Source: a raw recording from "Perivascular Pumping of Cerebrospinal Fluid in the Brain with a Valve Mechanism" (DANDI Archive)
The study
The authors imaged penetrating branches of the middle cerebral artery in living mice at two depths (0 and 100 µm), with air puffs to the whiskers, to study the blood-flow response to neural activity. They ask how arterial wall motion might move cerebrospinal fluid along the spaces around these vessels.

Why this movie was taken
It is one of many recordings in the collection, not chosen for what it shows, and may be uneventful. Female C57BL/6JRj mouse 312, 80 days old, recording 8; anaesthesia is not stated. Depth is 100 µm according to the session name, though the file's stock description says 0 µm. FITC dye in the blood makes vessel lumens bright, so lumen width reports diameter; the wall and surrounding fluid are not labelled. Single grayscale panel: the penetrating artery is the round profile near the centre, with other vessels around it. Baseline 0 to 30 s, air puffs 30 to 60 s, no stimulus 60 to 89 s (protocol timing). Each of 178 frames averages 57 raw frames (about 0.5 s; raw rate about 113 Hz), so heartbeat pulsation is not resolved. Contrast is fixed; motion and bleaching are not corrected; comb-like edges are a scan artefact. Scale not recorded; the picture may be rotated or mirrored.

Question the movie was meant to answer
Does the artery's lumen diameter at this depth change in relation to whisker stimulation, and if so, how and when?

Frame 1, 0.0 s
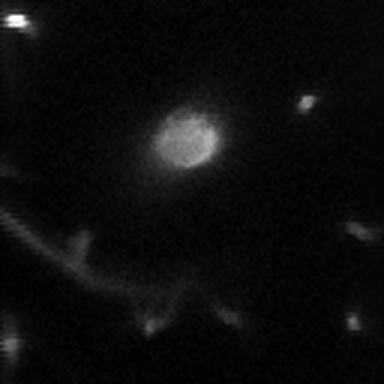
A penetrating arteriole carries blood from the pial branches of the middle cerebral artery down into the cortex, and here the dye-filled plasma shows its lumen cut nearly crosswise as a broad, slightly oval profile. Much narrower vessels, probably capillaries, surround it as small spots where they cross the plane and as a thin branching segment where they run along it. That mix fits the 100 µm label, but a shallower plane around a penetrating vessel could look much the same, so it does not settle the depth.

The unlabelled wall holds a ring of smooth muscle, whose tone sets the lumen width. In other work, active neurons, astrocytes and endothelium release or relay signals that relax this muscle within a second or two of whisker stimulation, so the arteriole widens and local flow rises. Tone also drifts spontaneously over roughly ten seconds. Because the wall borders a fluid-filled perivascular space, such movement could displace cerebrospinal fluid, which is what the authors are asking about.

At the start of baseline, before any air puff, the arteriole is open and well filled with labelled plasma, without a focal narrowing. One frame cannot reveal its resting tone or whether it is already oscillating; this width is simply the reference for what follows.

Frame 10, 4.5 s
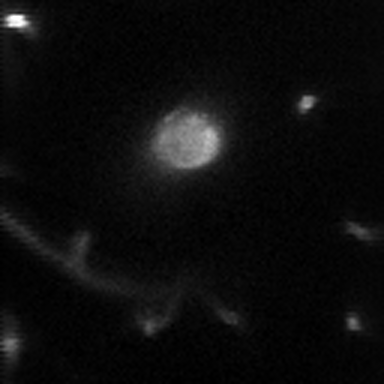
The arteriole widens by about 4 to 5% in the first few seconds, well before any air puff. Most of the gain is already made by 2.5 s, and the width has levelled off by 4.5 s. The lumen edge moves outward all round, most along the dim upper margin and least along the lower margin. Nearby capillary cross-sections hold their positions, so sideways tissue movement does not explain it.

If the wall moved, this probably reflects a small relaxation of the mural smooth muscle, either the slow drift in tone seen in other resting arterioles or a response to unrecorded whisking or arousal as the recording begins. A brief settling of focus when the scan starts could also bring a slightly different level of the arteriole into view. Either way, the first frame is narrower than the width that follows and makes a poor reference, and a response to whisker stimulation must exceed this variation.

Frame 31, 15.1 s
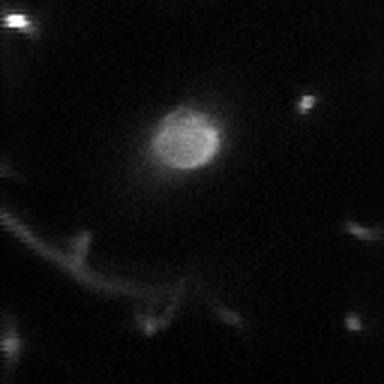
The arteriole holds its tone through this stretch of baseline. The lumen stays about as wide as it was at 4.5 s, with differences along its edge no larger than the flicker between neighbouring frames, and the nearby capillaries keep their places. The slight early widening neither grows nor clearly reverses. A slow tone cycle of around ten seconds should have shown some reversal by now, so any such oscillation must be too small to see here. Smooth muscle contraction and distending blood pressure are probably near balance, leaving little slow wall movement to push perivascular fluid; heartbeat pulsation could still do so unseen.

Within the lumen, plasma is brighter along part of the margin, while the opposite upper edge is dimmer and softer. Red cells exclude the dye and tend to leave a plasma-rich layer at the wall, but an obliquely cut vessel could also look this way. That soft edge makes small width changes there less trustworthy.

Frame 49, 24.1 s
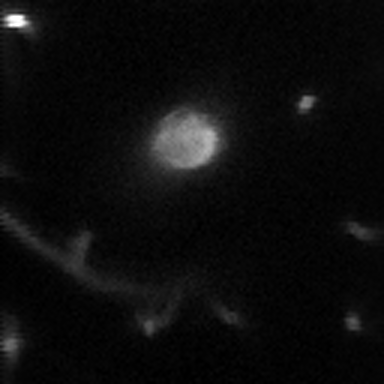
The arteriole narrows very slightly late in baseline, by about 1 to 2% from roughly 22 s onward. At 24.1 s a single frame is hard to tell from the flicker of the lumen's soft edge, but successive frames since 22 s mostly lie on the narrow side, so a small gain in smooth muscle tone is more likely than noise. It is far too small to count as a clear constriction. The capillaries keep their positions, so the tissue has not moved sideways appreciably.

The dimmer zone along the upper margin persists. Because it stays in one place, it probably reflects an oblique wall or a stable red-cell stream rather than a passing cluster of cells. The nearest capillary cross-section varies in brightness without moving, perhaps because the mix of dye-excluding red cells and plasma inside it changes.

With about six seconds left before the puffs, the arteriole offers a fairly steady reference, and its visible width leaves room for either dilation or constriction.

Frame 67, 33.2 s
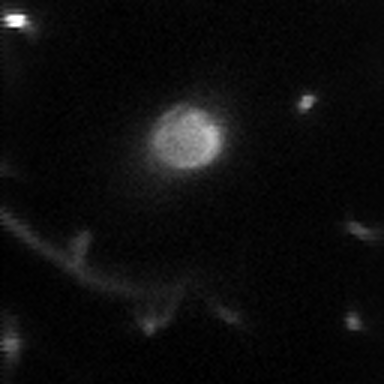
The arteriole begins to dilate about two and a half to three seconds after the air puffs start. Before that it sits a percent or two below its earlier baseline width, after a brief dip near 25.7 s, and it stays there through the first two seconds of puffs. The lumen then edges outward at 32.7 s, and by 33.2 s it is roughly 7 to 9% wider than just before, well beyond the earlier flicker. The upper margin and the shoulder beside the bright plasma move outward most, while the lower margin barely moves. Surrounding capillaries stay almost in place, so sideways tissue motion does not account for this.

The delay fits neurovascular coupling: whisker-driven cortical activity probably triggers vasodilator signals that lower smooth muscle calcium, letting blood pressure stretch the relaxing wall. In other work anaesthesia slows this coupling [PMC8270975], but the animal's state is not stated here. Because resistance falls steeply with diameter, even this modest widening could raise local flow. The outward wall movement may also squeeze perivascular fluid, which is not visible here. A spontaneous relaxation remains possible until the widening proves sustained during stimulation.

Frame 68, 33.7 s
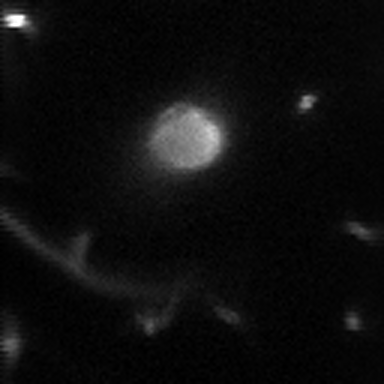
The arteriole continues to dilate between three and four seconds into the air puffs, so the widening at 33.2 s was not a one-frame fluctuation. In half a second its lumen gains about another 3 to 5%, which brings it roughly 10 to 12% above its baseline width. The gain is uneven: the upper margin and both of its shoulders move outward most, the plasma-bright side less, and the opposite side and lower margin least. The nearby capillaries stay in place, which argues against sideways drift.

Mural smooth muscle is probably still relaxing as vasodilator signals from active cortex accumulate, and blood pressure pushes the softened wall outward. The uneven expansion may mean that tone or tissue support differs around the wall, or that the vessel is cut obliquely. The timing favours a whisker-evoked response, but one still has to see whether it lasts through the puffs.

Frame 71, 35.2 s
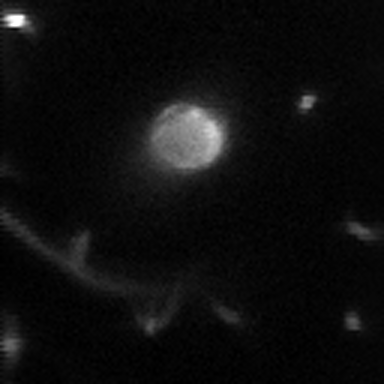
The arteriole holds the dilation it has gained, and its fast widening has slowed by about five seconds into the air puffs. The lumen gains only about 2 to 4% in a second and a half, against more in each of the preceding half-second steps, and now stands roughly 12 to 16% above baseline, depending on where its soft edge is taken. It becomes rounder as the plasma-bright side and the upper margin edge outward. Smooth muscle relaxation is probably nearing a balance with wall tension and tissue resistance, though this may be only a pause.

A thin plasma-bright rim now outlines the dim upper zone. This fits a red-cell-rich stream inside a plasma layer better than a merely soft, oblique edge, although a changed plane could also reveal it. The capillaries stay in place, so sideways movement of the tissue is small, but a slight shift in depth cannot be excluded.

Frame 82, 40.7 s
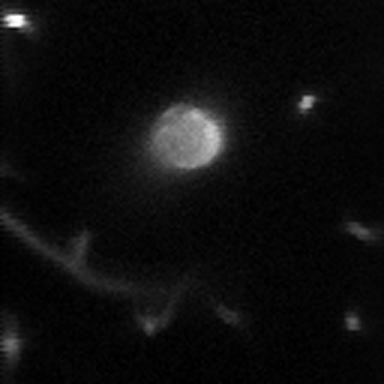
The arteriole starts to give back its dilation almost eleven seconds into the air puffs. Its lumen holds a plateau from about 35 to 39 s, so the slowing at 35.2 s was the start of that plateau rather than a pause before further widening. By 40.7 s it is about 3 to 4% narrower than on the plateau, well beyond the flicker, yet still roughly 8 to 12% above baseline. The plasma-bright side, the upper margin and its shoulders all draw inward by similar amounts, while the lower margin moves least.

A balance between vasodilator signals and smooth muscle tone would hold such a plateau; tone is now probably recovering as the cortex adapts to repeated puffs. Persistence for several seconds during stimulation favours a whisker-evoked response, although one trial cannot exclude spontaneous drift. Slow displacement of perivascular fluid probably paused during the plateau and may now reverse, but that fluid is not visible.

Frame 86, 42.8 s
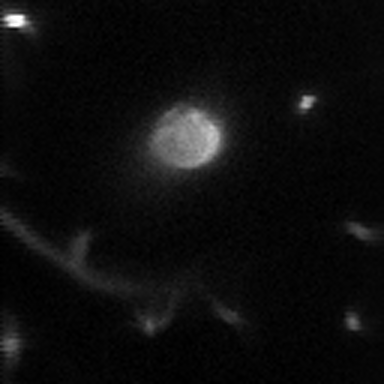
The arteriole continues to narrow while the puffs are still on and has now lost about half of its dilation. By 42.8 s the lumen is roughly 3 to 5% narrower than two seconds earlier. The upper margin and its dim shoulder draw inward most, the plasma-bright side somewhat less, and the lower margin only slightly. The retreat is gradual, slower than the initial widening, and the lumen becomes more oval again.

Smooth muscle is probably regaining tone as vasodilator signals weaken with adaptation to repeated puffs; a spontaneous tone cycle could look the same. The capillaries stay in place, so the narrowing is not a sideways shift of the tissue. A returning wall would let perivascular fluid refill, but that fluid is unlabelled.

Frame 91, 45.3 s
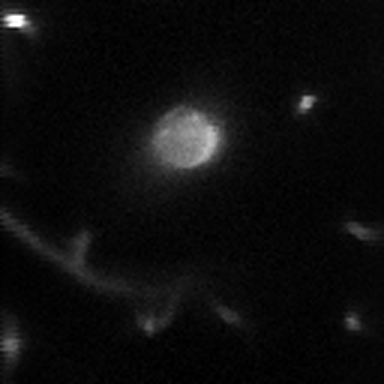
The arteriole keeps narrowing about fifteen seconds into the air puffs, at much the same gradual pace. From 42.8 to 45.3 s the lumen loses another 3 to 4%, so only about a quarter of the first dilation remains, roughly 3% above baseline. The upper margin draws in most, the plasma-bright side next, and the lower margin hardly moves, so the margins that moved outward most now return most. Smooth muscle has probably regained most of its tone even though the nominal stimulus continues, which fits waning vasodilator drive.

The plasma-bright side ends as a sharper crescent, and the shoulder above it dims and softens. A shift in the red-cell stream could do this by leaving less dye-filled plasma at that shoulder, so the softening by itself should not be read as local constriction; the narrowing is seen on other parts of the wall too.

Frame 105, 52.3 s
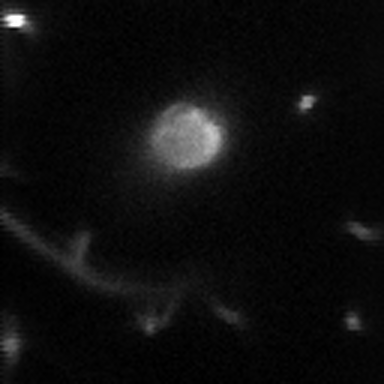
The arteriole dilates again about 21 to 22 seconds into the air puffs, after first returning to within a percent or so of baseline. The lumen finishes its earlier narrowing by about 48 s and stays at that near-resting width through 50.3 s. It is barely wider at 51.3 s, clearly wider at 51.8 s, and by 52.3 s about 7 to 10% wider than a second earlier. The upper margin moves outward most and the lower margin least, repeating the uneven pattern of the first dilation. Surrounding capillaries stay almost in place, arguing against sideways drift.

The first dilation therefore ended while the puffs were still on, and mural smooth muscle is probably now relaxing afresh, so steady adaptation cannot be the whole story. Renewed cortical drive, unrecorded whisking or arousal, a slow tone cycle, or a delayed vasodilator signal could explain a second dilation about nineteen seconds after the first. In awake mice, sustained whisker stimulation can recruit a late, astrocyte-dependent phase of dilation [PMC9780254], though there it adds to the early phase. Whether this widening lasts is not yet known.

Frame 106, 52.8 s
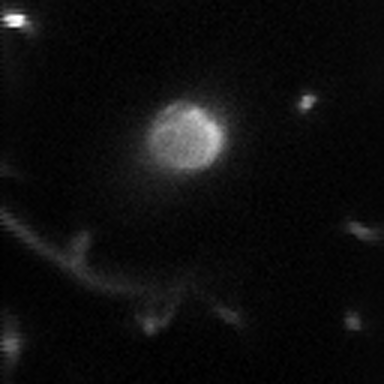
The arteriole keeps dilating almost 23 seconds into the air puffs, so the widening at 52.3 s was not a one-frame fluctuation. In half a second its lumen gains about another 3 to 5%, on the plasma-bright side and the side opposite it as well as along the upper margin, while the lower margin moves least. The capillaries stay in place. The arteriole is already about as wide as it was on the first plateau. Mural smooth muscle is probably still relaxing, with blood pressure stretching the softened wall, but the cause of this second relaxation remains unclear.

A thin plasma-bright rim again lines the dim upper zone, as at 35.2 s, which fits a red-cell-rich stream inside a plasma layer that becomes easier to see when the lumen is wide.

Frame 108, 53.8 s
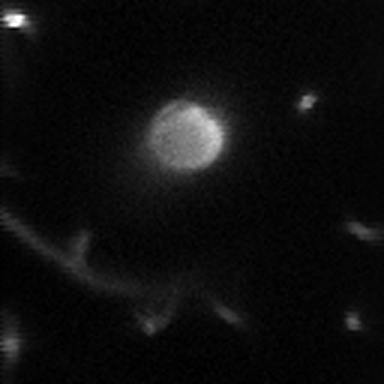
The arteriole reaches a second dilation wider than the first almost 24 seconds into the puffs, and the fast widening has slowed. Its lumen gains only another 2 to 4% after 52.8 s and stands roughly 15 to 20% above baseline, about 3 to 4% beyond the first plateau on the same measure. The lumen also becomes rounder as the dim upper shoulder fills out, and the lower margin hardly moves. Mural smooth muscle is probably approaching a new balance between relaxation and wall tension, as it did about two seconds after the first dilation began. A larger second dilation argues against simple fading of the response to repeated puffs.

The dim upper zone blends more evenly into the rest of the lumen, so red cells and plasma are probably distributed differently within the stream. That could make the shoulder look a little fuller, but the outer edge moves too. A small shift of the plane cannot be excluded.

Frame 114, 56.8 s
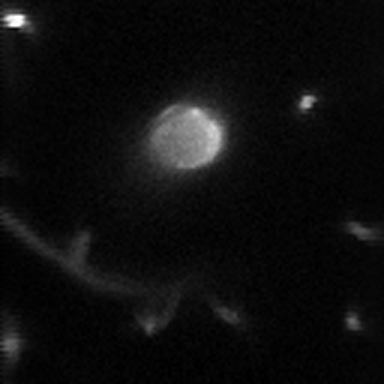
The arteriole begins to narrow again while the puffs are still on. The lumen slips by only about 2% from its peak up to 55.8 s, and by 56.8 s it is roughly 3 to 5% below the peak, with the upper margin drawing inward most. About three quarters of the second dilation still remains. Smooth muscle is probably starting to regain tone. Because the retreat precedes the nominal end of stimulation, puff offset cannot be its cause; fading vasodilator drive, the end of an unrecorded whisking bout or a slow tone cycle could be.

The dim upper zone separates again beneath a sharp, plasma-bright rim, so its blending at 53.8 s was temporary. The rim now shows while the lumen is wide but already narrowing, so it goes with a dilated lumen rather than with outward wall movement itself.

The capillaries stay in place, so sideways drift does not explain the narrowing. The inward wall movement would make room for perivascular fluid to return, though that is not visible.

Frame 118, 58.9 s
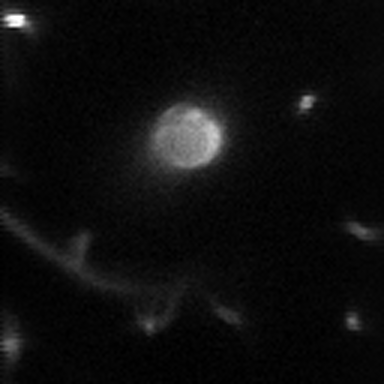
The arteriole continues to regain tone in the last seconds of the puffs. From 56.8 to 58.9 s the lumen narrows by another 4 to 5%, steadily rather than in one step, with the upper margin, its shoulders and both flanks all drawing inward and the lower margin moving least. Roughly half of the second dilation remains. Smooth muscle is probably contracting further before the nominal puff offset, as vasodilator drive wanes or a slow tone cycle turns.

The sharp plasma-bright rim fades into a broader dim upper zone by 58.9 s, so the red-cell and plasma pattern has probably shifted again, or the plane has. The capillaries stay in place, so this is not sideways drift.

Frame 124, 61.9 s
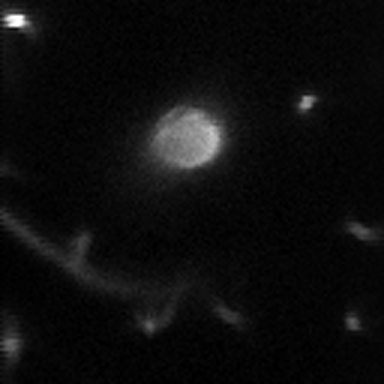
The arteriole keeps narrowing as the puffs end, mainly because its upper margin draws inward. The lumen loses another 3 to 4% between 58.9 and 61.9 s, with the upper margin and its dim shoulder moving most, the plasma-bright side less and the lower margin hardly at all. It is still about 4 to 6% above baseline two seconds after the nominal offset. The movement straddles 60 s and shows no abrupt step there, so smooth muscle is probably continuing to regain tone as earlier vasodilator drive decays, rather than responding sharply to the puffs stopping.

A thin plasma-bright rim reappears around a distinct dim upper band, probably a reorganised red-cell stream or a slightly different plane. The capillaries stay in place, so the narrowing is not sideways drift.

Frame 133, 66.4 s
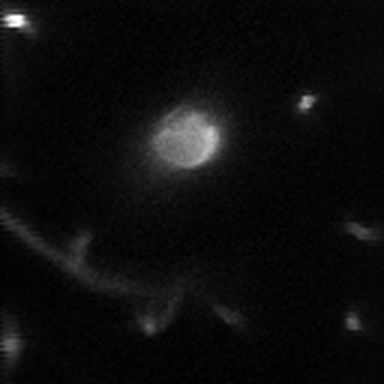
The arteriole completes most of its recovery between two and six and a half seconds after the puffs end. Its lumen loses another 2 to 4%, mainly as the upper margin, its dim shoulder and the plasma-bright side edge inward, and by 66.4 s it lies only about 2% above its baseline width. The lower margin stays put. Smooth muscle is probably close to its resting balance, with a little remaining vasodilation fading. This shows no sharp rebound constriction, and such slow, small wall movement would displace little perivascular fluid.

The clearer visual change is inside the lumen: the dim upper zone broadens and darkens beneath its thin plasma-bright rim, and the shoulder above the crescent softens. A shifted red-cell stream would exclude more dye there, so the smaller bright core overstates how much the lumen has narrowed. The capillaries stay in place.

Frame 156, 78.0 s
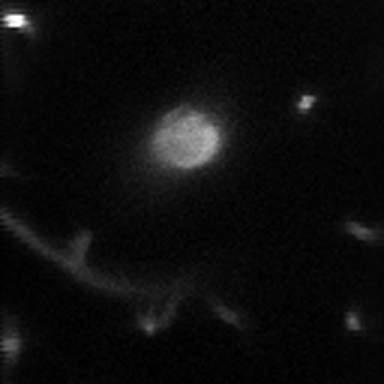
The arteriole stays close to resting tone from about six to eighteen seconds after the puffs end. Its lumen hovers about 2 to 3% above baseline until roughly 72 s, then settles by another percent or so by 78.0 s. The change is smaller than the frame-to-frame flicker and shows only in the average of many frames, so smooth muscle contraction and blood pressure are nearly balanced, with little slow wall movement to displace perivascular fluid.

The two dilations began about nineteen seconds apart, so a regular tone cycle should have produced another near 71 s. None appears, which weakens that explanation and modestly favours a link to stimulation, although irregular spontaneous changes remain possible in a single trial.

Inside the lumen, the plasma crescent and upper rim soften and the dim zone contrasts less with the core, so red cells and plasma are probably redistributing without much change in diameter. The capillaries stay in place.

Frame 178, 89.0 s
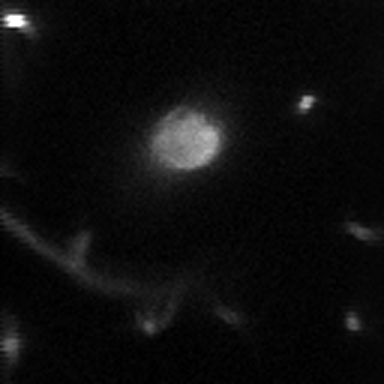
The arteriole holds its resting tone to the end of the recording, with no third dilation in the 29 s after the puffs. Its lumen drifts by no more than about a percent between 78.0 and 89.0 s and ends within about 1% of its baseline width, and the capillaries stay in place. Smooth muscle tension and blood pressure probably remain balanced, leaving little slow wall movement to displace perivascular fluid.

Inside the lumen, the plasma crescent shortens into a patch below a notched, dimmer shoulder, so the red-cell stream has probably shifted.

Across this trial, the clear dilations began about 2.5 to 3 s and 21 to 22 s into stimulation. The first had almost fully reversed by about 18 s into the puffs. The second was still roughly half present at puff offset and took until about 66 s to fall to within a few percent of baseline. That timing favours a whisker-evoked response, but the second dilation remains unexplained, and one trial without motion correction cannot exclude spontaneous tone changes or depth shifts.

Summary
A penetrating arteriole feeds the cortex, and the tone of its unlabelled smooth muscle sets the width of the dye-filled lumen. In other work, whisker-driven neural activity relaxes this muscle, lowering resistance and raising flow. Here the lumen widened by 4 to 5% in the first few seconds, then stayed steady apart from a narrowing of 1 to 2% late in baseline. It began to dilate 2.5 to 3 s after nominal puff onset, rose within about two seconds to a plateau roughly 12 to 16% above baseline, held it to about 39 s, and returned to within a percent or so of baseline by about 48 s, while the puffs continued. A second dilation began at about 51.5 s, peaked near 53.8 s at roughly 15 to 20%, wider than the first, and then declined. The ranges reflect where the soft lumen edge is taken.

The second decline began before the puffs ended, was about half complete at 60 s and brought the lumen to about 2% above baseline by 66 s. The last percent or two faded over the following ten to fifteen seconds, and no third dilation followed. Slow wall movement could displace perivascular fluid; in sleeping mice, lumen and perivascular space change reciprocally [PMC9941497]. That fluid was not visible here.

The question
Yes, within one trial: both dilations fall inside the stimulation period and far exceed the baseline scatter of about 1%. The steady lumen before the puffs, the rise at 32.7 to 33.7 s and the plateau to 39 s show a delayed dilation that suits neurovascular coupling. In another recording of this artery, and in another mouse, a comparable dilation begins at nearly the same time after puff onset, which makes chance timing of the first one unlikely. Two other recordings, one of them at the upper plane in this mouse, show little or no response, so it is not universal. The response was not sustained: it reversed mid-stimulation and recurred. Return toward resting width straddles puff offset without a sharp offset response or clear rebound constriction. Sideways tissue shift was under 1% of the lumen diameter. Possible depth shifts, spontaneous tone changes, unstated anaesthesia and conflicting depth labels limit the answer. Heartbeat-driven motion cannot be judged.

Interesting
1. The arteriole dilates twice during one puff period, about 19 s apart, and the second dilation is larger. The other recording of this artery also dilates twice, but its second dilation starts about 4 s earlier and is smaller than its first, so the second event is less tightly timed. Renewed arousal or whisking, a slow tone cycle, or a late astrocyte-dependent phase like that seen with sustained stimulation in awake mice [PMC9780254] could cause it; the quiet 29 s afterwards weakens a regular cycle. I am sure of the event, unsure of its cause. Repeated trials, unstimulated controls and recordings of whisking, pupil, neural and astrocyte activity would test this.

2. The upper margin moves most while the lower barely moves, in both dilations and in the other recording of this artery, but not in the responding artery of another mouse. It therefore looks like a lasting property of this vessel or of the way it is cut. Uneven tone or tissue support could make perivascular displacement one-sided, but oblique cutting could mimic it; the measured sideways tissue shift is too small to do so. Confidence is high for the asymmetry, low for its cause. Volume imaging with wall and perivascular labels would separate these.

3. A dim upper zone persists through the movie, and a thin bright rim outlines it mainly when the lumen is dilated (distinct at 52.8 and 56.8 s). The dim zone is also present in the other recording of this artery, so it is probably fixed by vessel shape or flow geometry. It may be a red-cell stream inside a plasma layer, which could bias diameter measured from dye brightness. Confidence is low to moderate. Labelled red cells, fast line scans and an endothelial label would test it.

